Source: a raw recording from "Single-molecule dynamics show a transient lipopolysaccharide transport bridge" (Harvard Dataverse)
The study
The authors label one subunit of the LPS transport machine (LptA, B, C, D or E) in bacteria (live Escherichia coli, inferred) and film single molecules by TIRF, at 0.1 s per frame for tracking or 0.5-1.3 s for spot lifetimes. Other recordings involve induced LptC variants or LpxC inhibition, with controls.

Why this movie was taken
It is one of several recordings of LptC spot lifetimes in untreated cells. Grey is fluorescently labelled LptC, the inner-membrane-anchored subunit (tag and dye unknown). Single channel; cell outlines are not shown; no stimulus is recorded. 150 frames, 0.50 s apart, 0-74.8 s, the start of a 400-frame, 200 s recording; exposure unknown. The view is a spot-rich 30.7 µm square crop, enlarged 2x to 0.080 µm per pixel, lightly smoothed, background subtracted, with fixed contrast (brightest objects saturate) and no bleach or drift correction. TIRF lights only the coverslip side of each cell. Spots are diffraction-limited and can vanish by bleaching, blinking or leaving the lit zone; some may be dye on the glass.

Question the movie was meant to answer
How do individual LptC spots behave over time in untreated cells, and how long does each remain visible at one position?

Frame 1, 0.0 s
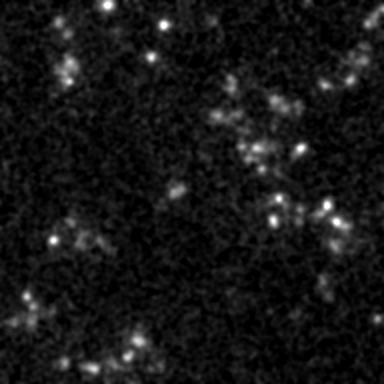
Gram-negative bacteria such as E. coli coat their outer membrane with LPS that is made at the inner membrane and must cross the periplasm. From other work, LptB2FG uses ATP to extract LPS from the inner membrane and push it through LptC, along a periplasmic bridge of LptA, to LptDE, which inserts it into the outer surface. LptC has one transmembrane helix and a periplasmic domain that docks onto LptA. An LptC held in a complete bridge should therefore be tethered to the slow-moving outer-membrane translocon, while an unbridged one should diffuse in the inner membrane. Spot lifetimes probe how long that tethering lasts, with bleaching and blinking setting an upper limit on what can be measured.

At the start, labelled LptC is spread over several groups a few micrometres across, probably single cells or small clusters of them. Within these groups, compact bright spots sit beside dimmer, hazier signal. The compact spots could be LptC held still during the exposure, and the haze could be moving, out-of-focus or crowded molecules, but one frame cannot separate these. The brightest may contain several labels, and isolated spots away from any group could be dye on the glass. Persistence at one position is the next test.

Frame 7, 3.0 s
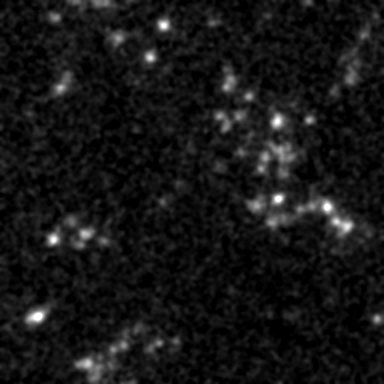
LptC appears to behave in two ways: some molecules stay put while others keep rearranging. Compact spots beside the left-hand group, in the lower right-hand groups and at the lower margin of the right-hand cluster hold the same position throughout these 3 s, as expected if LptC is docked in a bridge anchored to the outer membrane. Around them the dimmer signal changes pattern every half second yet stays largely within the same groups, which supports reading these as cells. Probably this is unbridged LptC diffusing in the inner membrane: at 0.13 to 0.4 µm²/s, measured for small inner-membrane proteins in E. coli (PMC4276291), a molecule would typically cover 0.5 to 0.9 µm between frames.

Other bright spots are newer or shorter. One in the right-hand cluster loses its compact form within 0.5 s; release, blinking or chance overlap could explain this. A new one there is compact at 2.5 s and still lit at 3.0 s, too recent to classify. The steady isolated spots outside the groups may be dye on glass, so persistence alone does not prove bridging.

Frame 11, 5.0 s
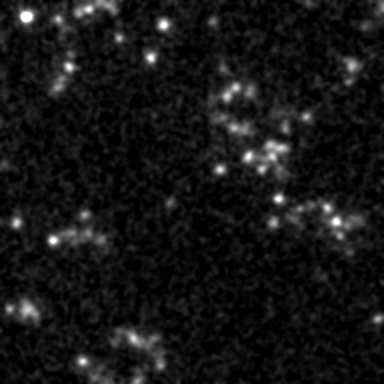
LptC molecules seem to be entering and leaving the immobile state while the mobile pool keeps reshuffling within the same groups. In the right-hand cluster, two compact spots sharpen by 3.5 s at its left edge and then hold position through 5.0 s. At about 0.1 µm²/s, a free LptC would rarely stay in one place for four frames, so these are good candidates for capture into a bridge, although a docked dye recovering from a dark state would look similar.

Loss is visible too. A bright spot in the upper part of this cluster dims between 3.5 and 4.5 s and is gone at 5.0 s, through release, bleaching or blinking. A neighbour lower down brightens until 4.5 s, then fades within one frame, more like brief overlap of molecules. Several older spots, including the one beside the left-hand group, have now lasted at least 5 s.

The very bright spot that appears near the upper left group at 4.0 s could be several labels together or dye landing on glass.

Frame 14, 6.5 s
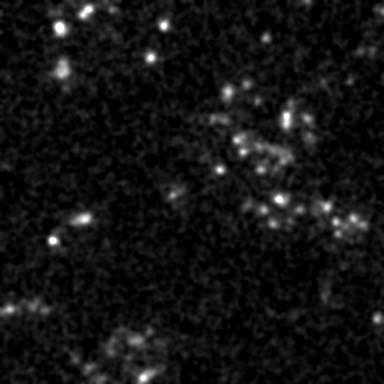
LptC sites are turning over on two timescales: a few hold for many seconds while others empty or refill within a frame or two. The spot beside the left-hand group has now kept its place for at least 6.5 s. Within the right-hand cluster, a spot at its lower edge also stays fixed over this interval while neighbouring signal rearranges, as expected for bridged LptC among diffusing molecules.

One candidate capture has ended: it dims at 5.5 s, and by 6.0 s a spot lies about 0.5 µm away, either the same LptC moved or another. Above it, diffuse signal at 5.5 s condenses into a bright elongated pair by 6.5 s, probably two or more molecules slowing close together.

In the lower right group, one bright spot blurs at 5.5 s and returns dimmer at the same place, so a brief loss of compact signal need not mean release. The very bright object from 4.0 s vanishes between 6.0 and 6.5 s; such abrupt loss makes several independently bleaching labels less likely, though saturation could hide earlier steps.

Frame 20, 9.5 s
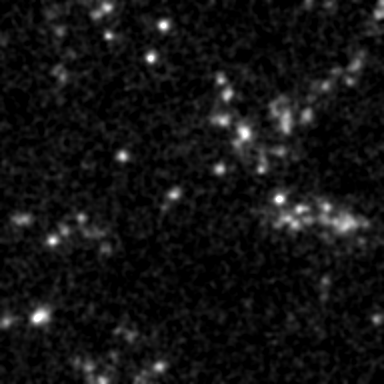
LptC keeps partitioning between a few long-held sites and a mobile majority. The spot beside the left-hand group has now stayed put for 9.5 s, and one at the upper edge of the lower right groups and two along the lower margin of the right-hand cluster hold throughout this interval. These remain the best candidates for bridged LptC, though immobility alone does not identify a bridge.

Other stops are short. The elongated pair from 6.5 s dims by 7.0 s and loses its compact form by 7.5 s, making it a weak case for stable capture. Inside the same cluster, one site stays occupied from 8.0 to 9.5 s but flares at 9.0 s, probably as a second LptC overlapped it. Another lasts from 8.0 to 9.0 s, then disappears.

Toward the upper right, dim LptC signal becomes a changing row several micrometres long, perhaps outlining an elongated cell or chain. A steady spot that appears at 8.0 s between groups could instead be dye landing on glass.

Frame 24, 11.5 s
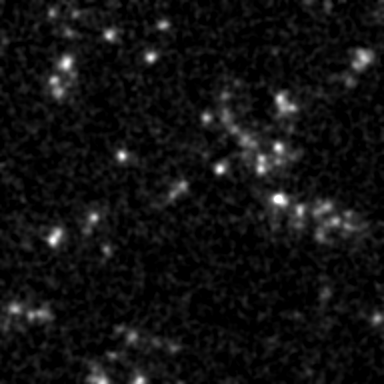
LptC stays divided between a few fixed sites and a pool that redistributes within each presumed cell. The spot beside the left-hand group has now held for 11.5 s, as have the site at the upper edge of the lower right groups and the two at the lower margin of the right-hand cluster over these 2 s. The left-hand spot looks elongated from 10.0 s on, probably because a second LptC settled less than a micrometre away.

Elsewhere stops are shorter. In the upper part of the right-hand cluster, one site is occupied from 10.0 to 11.0 s and empty at 11.5 s. The bright lower-left spot spreads into several dimmer ones by 11.0 s, more like crowded molecules dispersing than one dye bleaching.

The upper left group goes from haze at 11.0 s to three compact spots at 11.5 s, suggesting that mobile LptC slowed or entered the lit zone. Isolated spots also look softer at 11.0 s, so slight defocus may exaggerate this gain.

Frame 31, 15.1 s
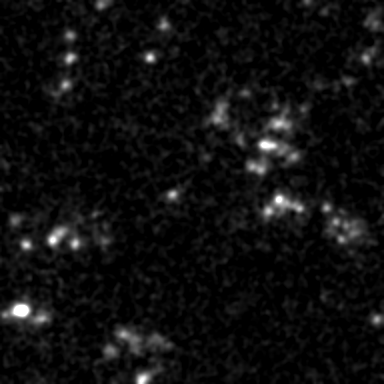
LptC keeps a few fixed sites while others fill or empty within seconds, and one bridging candidate ends here. The left of the two spots along the lower margin of the right-hand cluster, in place since 3.5 s, is faint at 12.6 s and gone by 13.1 s: a stop of about 9 s, ended by release, bleaching or blinking. The left-hand spot has now held for 15 s, but its companion is missing at 12.6 and 13.1 s and reappears by 14.1 s, so the second LptC did not settle stably as I suggested; passing or blinking molecules fit better. Just left of it, a new spot appears at 12.0 s and holds through 15.1 s, a fresh candidate for capture into a bridge.

The site at the upper edge of the lower right groups keeps its position without a clear step in brightness, although saturation could hide one, while mobile LptC gathers on both sides of it.

Several isolated spots vanish within about a second, one between 14.1 and 14.6 s. If these are dye on glass, bleaching or blinking must also shorten some apparent LptC lifetimes. The lower-left group nearly empties at 13.1 s, then regains an intense spot, probably overlapping molecules.

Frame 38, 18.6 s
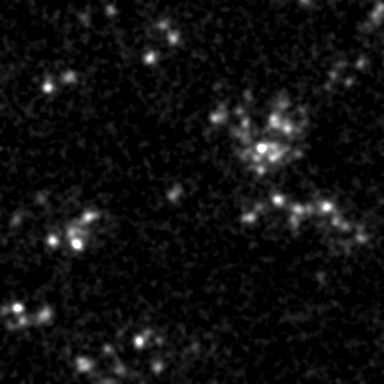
LptC's longest-held sites keep their places, but a newer bridging candidate has come to an end. The left-hand spot and the site at the upper edge of the lower right groups have both held for more than 18 s. The newer spot left of the former, present since 12.0 s, is faint at 18.1 s and gone at 18.6 s. That is a stop of about 6 s, ended by release, bleaching or blinking. Meanwhile a spot about 2 µm away in the same group, lit since about 15 s, saturates by 16.1 s and stays fixed, a new candidate that may hold several labels.

The intense lower-left spot resolves into separate spots from 16.1 s, which supports overlapping LptC molecules rather than one bright complex. In the right-hand cluster, the brightest signal shifts almost 1 µm between 16.1 and 17.6 s, then holds its new place through 18.6 s. Two separate spots are lit at 16.6 s, so handover between neighbouring molecules fits better than one slowly moving LptC, and the last position may be a capture.

The upper left group's three spots blur into haze by 16.1 s, then a different compact spot holds from 18.1 s, so those earlier stops were brief.

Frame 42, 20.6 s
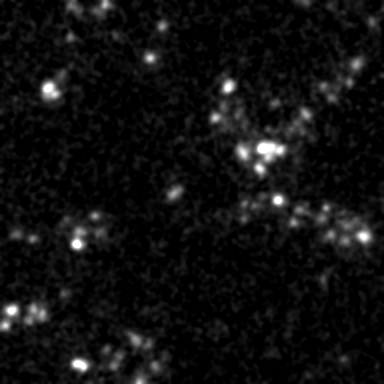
One of LptC's longest-held sites has now emptied: the spot beside the left-hand group is still bright at 19.1 s, faint at 19.6 s and gone by 20.1 s. Its roughly 19 s stay is a minimum, because it was already there when filming began and bleaching or blinking could have ended the signal without LptC leaving a bridge. A bright spot about 2 µm away, in the same group, stays lit, so a general loss of focus is unlikely. The site at the upper edge of the lower right groups also persists, now beyond 20 s.

In the right-hand cluster, LptC stays at a bright central site and at one on the lower margin. A neighbour about 1 µm from the central site becomes prominent at 19.6 s, and the two run together by 20.6 s, probably crowded molecules overlapping. Meanwhile the cluster's upper spots disperse, consistent with mobile LptC redistributing. Elsewhere, an isolated spot disappears between 19.6 and 20.1 s, consistent with dye bleaching.

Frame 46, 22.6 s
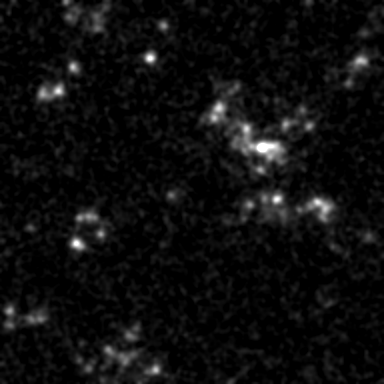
LptC keeps a few anchored sites while the mobile pool around them regroups. The site at the upper edge of the lower right groups has now held for over 22 s. The central site in the right-hand cluster stays in place while the signal fused to it separates at 21.1 s and rearranges, which supports overlap of a held LptC, or several, with passing molecules. Below it, the lower-margin spot dims by 21.6 s without moving, perhaps losing one of several labels.

The far end of the lower right groups nearly empties by 22.1 s as LptC signal brightens about 4 µm away. At 0.1 µm²/s, a molecule would typically cover only 0.9 µm in 2 s, so mass migration is unlikely; bleaching, local dispersal or that part of a cell lifting from the lit zone fit better. A steady isolated spot argues against general defocus.

In the left-hand group, one site persists and another appears at 21.1 s and holds through 22.6 s, a fresh capture candidate.

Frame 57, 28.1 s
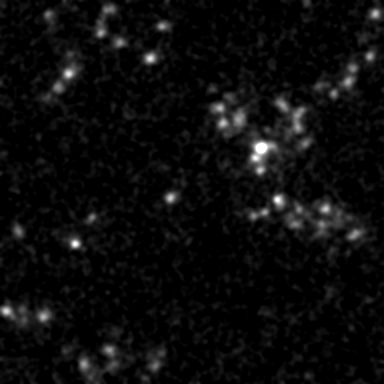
LptC's long-held sites persist while the molecules around them keep exchanging. The site at the upper edge of the lower right groups has now lasted over 28 s, and the central site in the right-hand cluster and the brightest spot of the left-hand group also hold throughout. The central site saturates, so it may contain several LptC molecules.

Dimmer sites have been just as stable. The right-hand cluster's lower-margin spot, one site in the upper-right row, and two within the lower right groups, about 2 and 4 µm from the upper-edge site, have all stayed in place since filming began. The lower-margin spot softens near 24.6 s but never leaves its position, so its occupancy is continuous so far.

Shorter stops continue. Another spot beside the central site is present at 26.1 and 27.1 s but gone at 28.1 s. In the lower-left group, one site holds from 24.6 to 27.1 s, then signal appears about 1 µm away instead, through movement or replacement.

The far end of the lower right groups refills by 24.6 s, so its earlier emptying probably reflected redistribution or temporary exit from the lit zone more than bleaching.

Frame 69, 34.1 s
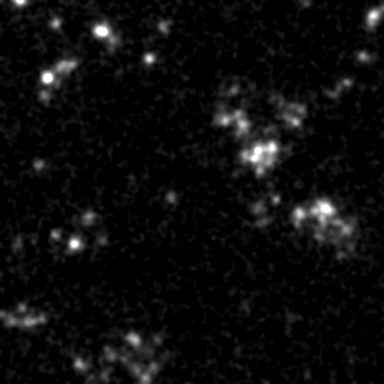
Another long LptC attachment partly ends here: the site at the upper edge of the lower right groups drops sharply between 30.1 and 31.1 s, after more than 30 s. A faint spot remains at nearly the same place through 34.1 s, so probably one label bleached or left while another LptC stayed tethered.

The saturated central site of the right-hand cluster also gives way. It persists to 31.1 s, is no longer distinct at 32.1 s, and dimmer, crowded signal follows. A neighbouring site about 0.9 µm away was already lit, so handover of one molecule is not needed to explain this. The lower-margin spot keeps its place throughout, strengthening the case for a tethered LptC there.

The brightest left-hand spot also holds, while a site just above it flares at 30.1 and 32.1 s but is dim between, as with blinking or repeated visits. Near the upper left, a fixed site brightens by 32–33 s, probably as more LptC arrives.

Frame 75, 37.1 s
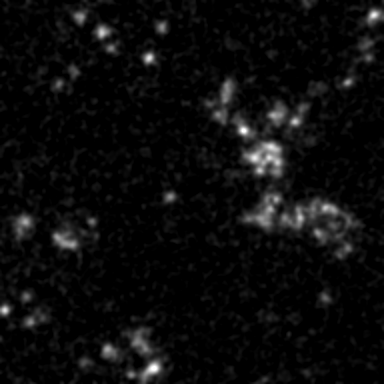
LptC loses its compact form at two left-hand sites and appears at a new one in the right-hand cluster. The brightest left-hand spot, held since about 15 s, keeps its place to 36.6 s, then becomes a dimmer arc at 37.1 s. A newer stop farther left, clear from 35.1 s, broadens in the same frame while isolated spots stay compact, so general defocus is unlikely. Losing a compact spot to spread signal is what release would look like, since bleaching alone leaves darkness. But one frame cannot separate an ending from a dark spell masked by passing LptC, or from that cell shifting in the lit zone.

In the right-hand cluster, a bright spot appears within one frame at 36.1 s, about 1.6 µm from the lower-margin spot, and keeps its place to 37.1 s, a fresh capture candidate. The lower-margin spot and one in the cluster's upper right arm hold for all 3 s, so tethered LptC probably remains there.

In the upper left group, a bright spot lit only since 34.1 s disappears with its neighbour between 34.6 and 35.1 s.

In the lower right groups, an intense spot at 36.1 s gives way to a patch about 3 µm wide by 37.1 s. That is too far for typical diffusion, so other LptC molecules probably moved locally or entered the lit zone.

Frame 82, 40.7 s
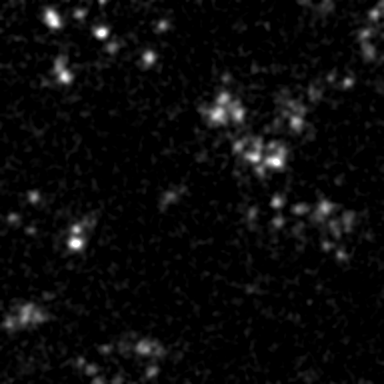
Thinning of the mobile LptC pool in the right-hand cluster exposes several molecules that stay put. As the crowded signal clears by 39.2 s, four spots about 1–2 µm apart stand out, including the lower-margin one. All keep their places from 37.7 s to 40.7 s, though one is faint by the end. The upper right arm's spot holds too. Separate fixed sites suit individual LptC molecules tethered in bridges better than one large assembly.

In the left-hand group, the bright spot lost to an arc at 37.1 s is compact again by 38.2 s, within about 0.15 µm of its old place, and saturates by 39.2 s. A dark spell of about a second, brief displacement of that cell, or recapture at the same site could explain this, so the earlier loss need not have been a release. Its saturation suggests several labels or overlap.

The wide patch in the lower right groups breaks into sparse spots, so most of its LptC was only briefly there. The lower-left group goes from nearly empty to a row of spots at 39.2 s, then haze, again without stable capture. The isolated spot between groups smears and changes shape, but its centre keeps the place it has held since about 8 s, so a second emitter close by fits as well as moving LptC.

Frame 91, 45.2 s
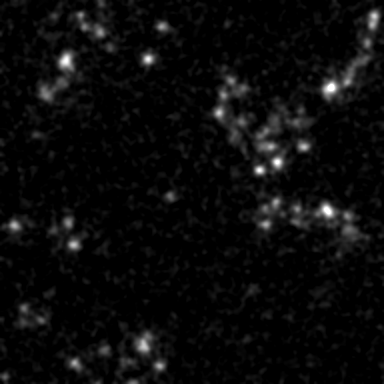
LptC keeps two sites fixed at the lower edge of the right-hand cluster, about 1.6 µm apart, while its neighbours reshuffle from frame to frame. Both last from 40.7 to 45.2 s, even when passing signal fuses them at 43.2 s, as expected for separately tethered molecules. In the cluster's upper part, three bright spots fade by 41.2 s. Many compact spots line up there at 44.2 s but mostly blur by 45.2 s, more like slowed or crowded mobile LptC than capture.

The left-hand site, held since about 15 s apart from its fade near 37 s, dims sharply between 41.7 and 42.2 s but keeps its place. One of several labels probably bleached or left. One site in the lower right groups, occupied since filming began, also stays lit throughout, flaring at 43.7 and 45.2 s, perhaps as other LptC molecules overlap it.

Toward the upper right, a site held since the start stays in place while signal around it changes. At 45.2 s an intense spot lights up 1.3 µm from it, so this is a separate LptC that has just stopped or entered the lit zone. The isolated spot between groups is compact again in place.

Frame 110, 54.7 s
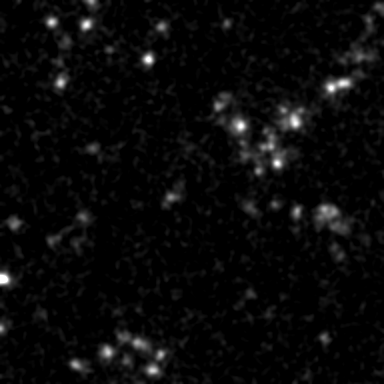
LptC now holds two neighbouring sites toward the upper right as well as the pair at the lower edge of the right-hand cluster. The lower pair still occupies the same places at 54.7 s, the right one since 36.1 s and the left one since filming began, though the left one dims at 53.2 s. In the upper right, the bright spot from 45.2 s stays put, now for more than 9 s, and is a strong bridging candidate. Its neighbour 1.3 µm away is the dimmer site held there since the start, clearer now than in the first half minute. Most of the row beside them fades, so mobile LptC probably dispersed, bleached or left the lit zone.

Elsewhere stops are shorter. In the cluster's upper arms, bright spots at 51.7 s are replaced by 53.2 s, and two others appear at 54.7 s. The left-hand group's lower site, in place since about 15 s, is lost after about 50 s, and a bright spot there at 53.2 s gives way to haze by 54.7 s, through release or bleaching with other molecules arriving. The saturated isolated spot, new by 53.2 s, could be dye landing on glass.

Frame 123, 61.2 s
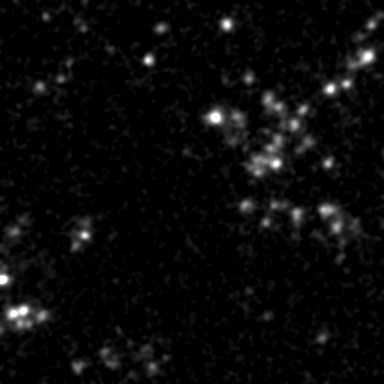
LptC remains held at the two neighbouring sites toward the upper right, the brighter for 16 s and the other for the whole 61 s. It also stays at the right-hand site of the lower pair, which keeps its place while mobile LptC crowds around it at 56.7 s. The left member fluctuates in brightness but remains in position, so blinking, label loss or overlap there is more likely than a change of site.

In the right-hand cluster's left arm, a site saturates at 55.7 s, is dark by 56.7 s, and has a bright spot again at 59.2 s, gone by 60.2 s. Separate visits by LptC, or a blinking tethered one, would fit. The intense spot about 2 µm away at 61.2 s was already dimly lit at 60.2 s, and probably gained another label. A new fixed spot just right of the cluster lasts from 57.7 s, but could be dye on glass.

The lower-left group, nearly empty before, fills from 59.2 s with several compact spots; many molecules appearing together suggest that part of a cell entered the lit zone.

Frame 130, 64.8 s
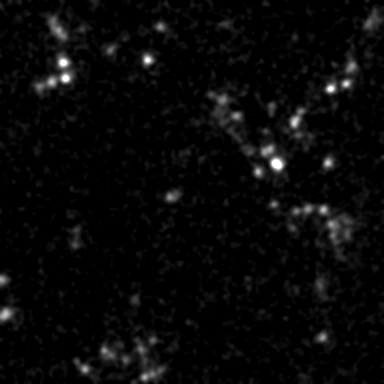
LptC holds its best-anchored sites while much of the mobile pool spreads out or leaves view. At the lower edge of the right-hand cluster, the right member of the pair stays fixed and brightens further even as signal around it clears from 63.3 s. Passing molecules are therefore a weak explanation; another LptC probably joined this site, though saturation makes the gain hard to size. Its left partner still flickers in place. The two upper-right sites persist, the brighter now for about 20 s.

In the cluster's left arm, the intense spot from 61.2 s elongates within half a second, then gives way to a curved band of dim LptC. It was probably a brief overlap, and the band probably follows a cell's membrane. One lower-right site, occupied since filming began, also holds to 64.8 s.

The left-hand groups largely empty by 63.3–63.8 s, while the upper left group gains compact spots, one fixed from 63.3 s. Two bright isolated spots drop sharply by 62.2 s, but dim signal stays at each place. Each probably carried more than one label or sits beside a second dye, so a sharp drop need not empty a site.

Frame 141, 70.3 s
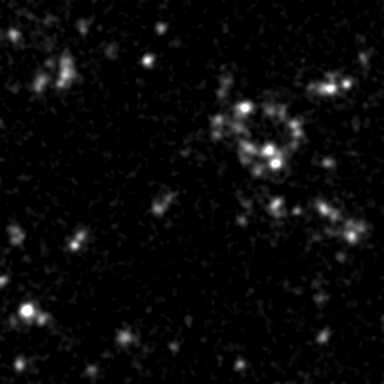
LptC stays at its strongest anchored sites while mobile molecules redraw the rest of the right-hand cluster. Of the two upper-right sites, the brighter has now held for about 25 s and the other since filming began. The right member of the lower pair also keeps its place, but dims from saturation by 67–68 s and brightens again by 70.3 s, consistent with a label blinking, or leaving and being replaced, at an occupied site. On the cluster's right arm, another site stays fixed throughout these 5.5 s, a further bridging candidate.

By 70.3 s, the cluster's LptC traces a ring about 5 µm across, far wider than one E. coli cell, so several cells probably surround a gap. A bright spot on its upper left sharpens after 69.3 s, too recently to call a capture. Just above the lower pair, a dim site already present for tens of seconds brightens, probably as another LptC joins or overlaps it.

Stops elsewhere are brief. The upper left group's fixed spot gives way by 66.8 s to one about 0.7 µm away, then to haze. A lower-left spot, lit from 66.3 s, dims by 69.3 s but stays in place as signal intensifies about 1.2 µm away, so a second LptC explains this better than movement.

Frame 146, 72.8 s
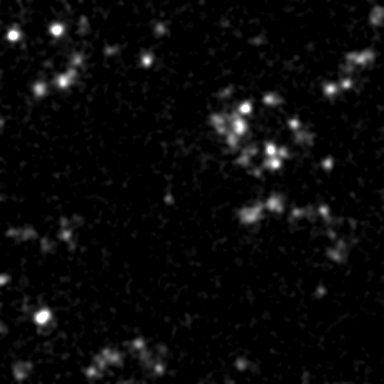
LptC now looks held at one more site in the right-hand cluster. The spot at its upper left, which I called too recent to judge, keeps its place from 70.3 to 72.8 s while dimmer signal between the fixed sites changes every frame. The site just above the lower pair, dim for tens of seconds before 70.3 s, stays bright in place, as if a second label has stayed there. It lies about 1.2 µm from the lower pair's right member, which dims at 71.3 s but stays put, so these are probably separate tethered molecules. The pair's left partner is now faint. The two upper-right sites persist, the brighter for about 28 s, whereas a bright spot above them at 71.3 s is gone within a second.

In the lower-left group, two LptC sites about 1.3 µm apart coexist until the left one disappears by 72.8 s, leaving the right one saturated. Because both were lit together, replacement explains this better than movement.

Near the lower edge, one compact spot gives way to scattered signal spanning about 6 µm. That is too far for simple diffusion from one site, so other LptC probably entered the lit zone.

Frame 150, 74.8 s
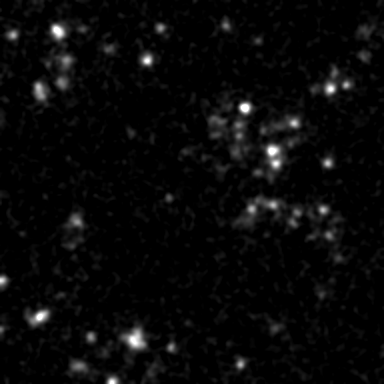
LptC ends this segment still split between anchored molecules and a shifting pool. The right member of the lower pair stays put, about 39 s after it appeared, and its faint left partner still occupies the place it had at the start. The brighter upper-right site reaches 30 s, and its dimmer neighbour spans the whole 75 s. The spots above the lower pair and at the cluster's upper left also hold, strengthening the case for tethering. Just below the latter, an intense LptC spot at 73.3 s breaks into faint signal by 74.8 s, probably crowded molecules dispersing.

Dark gaps remain a problem for lifetimes. An isolated upper-left spot vanishes by 73.8 s and returns dimmer in place at 74.8 s, most simply by blinking. In the lower-left group, signal returns about 1.2 µm left of the bright site at 73.3 s, so the left site's loss need not have been a lasting departure.

Near the lower edge, scattered LptC gives way to a lobed spot, probably overlapping molecules. The longest stops are still unfinished, so their durations are minimum values for site occupancy, not proven single-bridge lifetimes.

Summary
From other work, LptC sits in the inner membrane and passes LPS to the periplasmic LptA bridge. Docking there should tether it to the nearly immobile outer-membrane translocon. Unbridged LptC should diffuse, as a single-helix test protein does at about 0.2–0.4 µm²/s (PMC4276291), although inner-membrane TonB is confined to a radius near 0.27 µm (PMC5147803).

The movie fits a two-state picture. Within presumed cells, dim LptC signal rearranged every half second and about 70% of fixed stops lasted 1 s or less, while a few sites stayed put. Four dim to moderate sites kept their places essentially for all 75 s: the left member of the lower pair, the dimmer upper-right site and two in the lower right groups. The left-hand site held to 19.6 s and its neighbour from 15 to about 50 s, with a 1 s fade at 37 s. The site atop the lower right groups dropped sharply after 30.1 s and stayed dim to about 40 s. The right member of the lower pair appeared at 36.1 s and the brighter upper-right site by 45.2 s; both last to the end.

Some early readings failed: the left-hand site's companion did not settle, and the apparent release at 37.1 s reversed in place.

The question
Partly answered. Most stops last about a second, some 6–20 s, and the best sites 30 s to the full 75 s. The left-hand site (0.0 and 11.5 s frames, absent at 28.1 s) shows an ending; those lasting to the end are unfinished. Chance overlap in crowded groups cannot make the long ones: shuffling spot positions between frames leaves no fixed stay of 5 s.

These are occupancy times, not bridge lifetimes. Crowding hides replacement, and blinking can split one stay. Two isolated spots, probably on glass, persist in every frame, and others vanish abruptly, as in bleaching. Stays of 20 s or more are about five times denser inside the groups than outside. But in a sibling recording with cell outlines they were no denser on cells than off them, so dye stuck beneath cells remains a real alternative. A lifetime distribution needs automated tracking, drift correction and a bleaching control.

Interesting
1. LptC signal occupies four sites throughout, including the left one of the lower pair, despite flicker. Their shared shift of about 0.4 µm matches the isolated spots, so it is stage drift. A stable bridge, recapture at a lasting translocon, or glass-bound dye would fit. Confidence: high for the sites, low for the cause. Label LptD in a second channel, and compare with fixed cells and cell outlines.

2. Mobile LptC remains plentiful at 74.8 s. Between the first and last 7.5 s, signal above background falls only about 6% in the right-hand cluster, but about 40% in the lower right groups and over half in the left-hand group. Unbleached molecules may diffuse in from each cell's unlit side, although slow bleaching and chance arrivals could also suffice. Confidence: low. Vary laser power, or bleach whole cells and look for recovery.

3. LptC patches empty or fill together within seconds: the far end of the lower right groups is nearly empty at 22.1 s and refilled by 24.6 s, and the lower-left group fills from 59.2 s and thins by 62.2 s. Cells may rock through the lit zone, or LptC may redistribute. Confidence: low. Add a uniform membrane marker and cell outlines; joint changes would indicate cell movement.

